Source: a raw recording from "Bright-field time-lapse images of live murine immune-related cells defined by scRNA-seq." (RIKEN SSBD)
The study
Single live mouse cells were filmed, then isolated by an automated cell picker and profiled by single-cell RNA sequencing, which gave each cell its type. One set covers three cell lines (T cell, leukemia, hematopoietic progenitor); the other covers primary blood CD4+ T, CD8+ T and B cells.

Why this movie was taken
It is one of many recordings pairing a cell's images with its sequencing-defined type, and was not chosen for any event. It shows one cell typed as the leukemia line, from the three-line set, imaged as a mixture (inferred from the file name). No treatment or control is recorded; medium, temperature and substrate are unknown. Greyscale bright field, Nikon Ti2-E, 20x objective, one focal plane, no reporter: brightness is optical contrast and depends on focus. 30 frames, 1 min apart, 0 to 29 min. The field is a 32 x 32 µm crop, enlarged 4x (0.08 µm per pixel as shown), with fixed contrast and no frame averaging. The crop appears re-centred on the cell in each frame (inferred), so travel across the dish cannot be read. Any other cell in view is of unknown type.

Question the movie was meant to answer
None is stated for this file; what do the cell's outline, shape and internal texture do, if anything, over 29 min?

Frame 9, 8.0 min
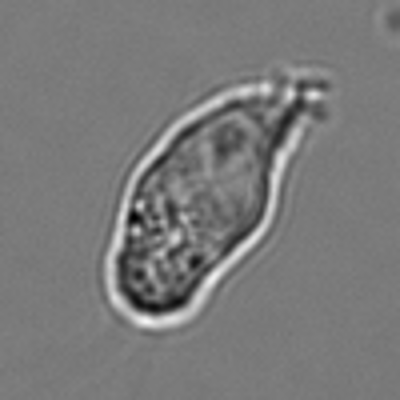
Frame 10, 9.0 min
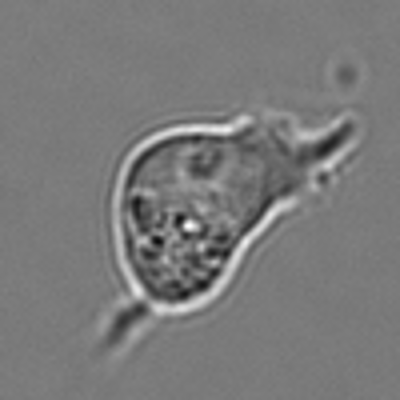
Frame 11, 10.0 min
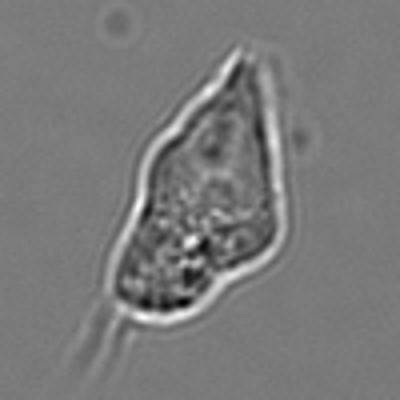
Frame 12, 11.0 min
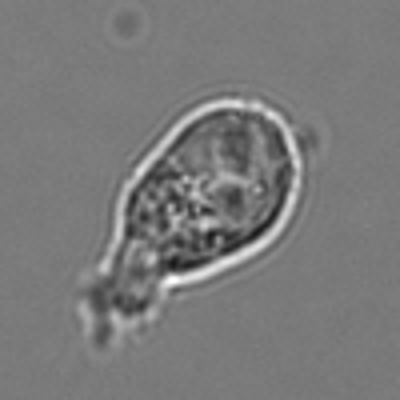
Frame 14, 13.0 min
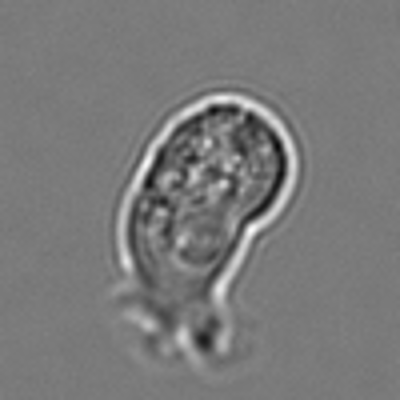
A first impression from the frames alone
The trailing stalk's base swells one minute before that pole becomes the new front. Seen: a stalk trails from the granule-packed pole at 9-10 min. Its base becomes a knobbly clump at 11 min, then a column at 12 min, and the cell reverses that way. A stalk is clear again at 23 min, gains a dark bulb at its base at 24 min, and opens into a ragged column at 25 min as the cell moves about 8 µm back. At 3 min a flap also stands on the stalk side as the cell backs up, although the 4 min lobe grows elsewhere. Inference: the tether root may be where the rear cortex yields. The tether could pull the cell back, deliver recoiled membrane, offer the only gripped route, or only mark a site that weakens for another reason. Known: retraction fibres usually mark a rear that is left behind, so a recurring rear-to-front switch at the stalk is less expected.

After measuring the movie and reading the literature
Leukaemia cell reverses along its own trailing thread
In one crawling mouse leukaemia cell, two of three large reversals began with a swelling where a trailing thread joined the rear, but two other thread-bearing cells neither swelled nor reversed, and nothing here shows that the thread causes the turn.

A crawling leukocyte usually drags a uropod, and thin retraction fibres may stay stuck to the dish behind it. The first reader saw such a stalk thicken at its root one frame before the cell reversed.

What cannot be tested comes first. No thread was cut, no actin or membrane was imaged, frames are a minute apart, and no reversal occurred with a clearly off-axis thread. Cause and mechanism are therefore open.

The sequence itself is real in one cell. The depositors' crop follows the cell, so I recovered motion from the fixed background (96 of 97 accepted pairs agree). In dish coordinates the cell runs up-right to 10 min, trailing a stalk. At 11 min it stands still (0.9 um) with a clump at the stalk root, then backs up 4, 11 and 9.5 um in successive minutes, within 1.5 um of its outbound path. At 24 min a dark bulb appears on a dish-fixed stalk while the body is still; a minute later the body has moved 8 um that way. The contrast rises survive jittering the measuring box. Of three large stalkward reversals, two show this warning. The one at 2-3 min does not, and a dark, wide root at 9 min was followed by movement away.

What it means is less special. A fibre hangs from the rear, so reversal must run toward it. In 3 of 3 events the new heading fits 'opposite to the previous heading' (2-13 deg off) better than the stalk direction (11-46 deg). A protrusion that starts before the body moves is how cells normally set off. Two other leukaemia cells carry long threads; in 60 frames neither shows a root swelling or reverses along the thread. A thread is therefore not sufficient. Whether swelling predicts reversal in other cells is untested, because neither swelled.

Whether the thread helps choose the site stays open. The bulb sits on it within about 1-2 um, and the retracing at 11-14 min is close. The nearest paper I opened shows cells reversing at the edge of their own footprint and retracing it (PMC8257581); daughter cells respread along retraction fibres (PMC7614879). HL-60 cells stimulated at the back can U-turn (PMC10553818). What is left as new is only the timed swelling at the thread root in a non-dividing leukaemia cell. The record has no paper.

Verdict: observation confirmed in one cell, two events. Best reading: ordinary polarity reversal with the stalk marking the rear; guidance by the thread about 13-15%.

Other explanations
1. Thread as adhesive route: with the old front failing, the cell respreads along the fibre or track it just left (about 15%). For: swelling on the thread in 2 events, near-exact retracing in B. Against: no reversal in the two other threaded cells; heading fits the stalk less well than plain reversal in 3 of 3; in C the return is only within 1.4-2.0 um and then departs (3.3 um at 27 min). Test needed: off-axis threads or cutting; not possible here.
2. Elastic pull-back by a taut tether, or recoiled tether membrane forming the bulb (about 5%). For: fast steps of 8-11 um/min. Against: the body does not move as the bulb forms; the rear opens into a broad ragged column; B continues for three minutes. Test needed: second-scale imaging, cutting.
3. Local cortex weakening at the root, giving a bleb (about 4%). Compatible; needs actin/myosin imaging.
4. Artefact (about 1%). Crop re-centring could fake or hide movement, so it was removed by background registration. Frames are single, unaveraged exposures; bicubic enlargement and fixed contrast cannot make a swelling at one pole. One focal plane means part of the contrast rise could be a structure coming into focus, but the clump becomes a column or ragged front one frame later. 1-min sampling and an excerpt of 30 frames limit timing and count.

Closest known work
Nearest: PMC8257581 (opened at search passages): motile cells on 1D/2D micropatterns leave long-lived footprints, reverse polarity at the edge of the visited area and retrieve their path. Same: reversal and retracing of one's own track. Differs: patterned substrates, hours rather than minutes; no thread-root swelling in the passages read.
PMC7614879 (opened at passages): daughter cells respread along retraction fibres. Differs: after mitosis, epithelial cells.
PMC10553818 (opened at passages): HL-60 cells stimulated at the back make U-turns or depolarise; the back is less responsive. Differs: optogenetic stimulus, no thread.
PMC2808253 (opened at passages): leukaemic T cells in Y-27632 have long tails stuck to the substrate that eventually retract as the cell goes forward; similar tail, opposite outcome.
PMC10165398 (opened at passages): mitotic retraction-fibre tips stay in place to guide respreading but slip on Accutase detachment.
Left as new: only the timed sequence of a root swelling, then reversal along the thread within about a minute, in a non-dividing amoeboid leukaemia cell (2 events, 1 cell). Ten title/abstract searches are a weak test of absence.

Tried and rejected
- Reading motion from the crop: replaced by masked background registration.
- Apparent 8 um backward jump in plate9_69 at 24->25 min: misregistration. Its peak has no contrast (5.8 against 5.6); the 23->26 pair (8.1 against 5.5) with 25->26 implies a forward move.
- plate9_69, 6->7 min: the centroid does step 3.8 um back, up-left. The thread then points down-left from a persistent rear knob, which bears no swelling, so this is not a reversal along the thread. My earlier explanation, that the mask lost the knob, is withdrawn: the knob is visible.
- plate14_3 tracking has an unsupported 90 um step; not used.
- Stalk direction as predictor beyond 'opposite of previous motion': no advantage, 0 of 3 events.
- Visible stalk as predictor of the next step: of 12 frames scored, only 2 were followed by a step over 5 um toward the stalk, and 2 by a step of 5 um or more away; the 12 are frames where I annotated a stalk, not all frames.
- Gain-4 views were saturated; not used.

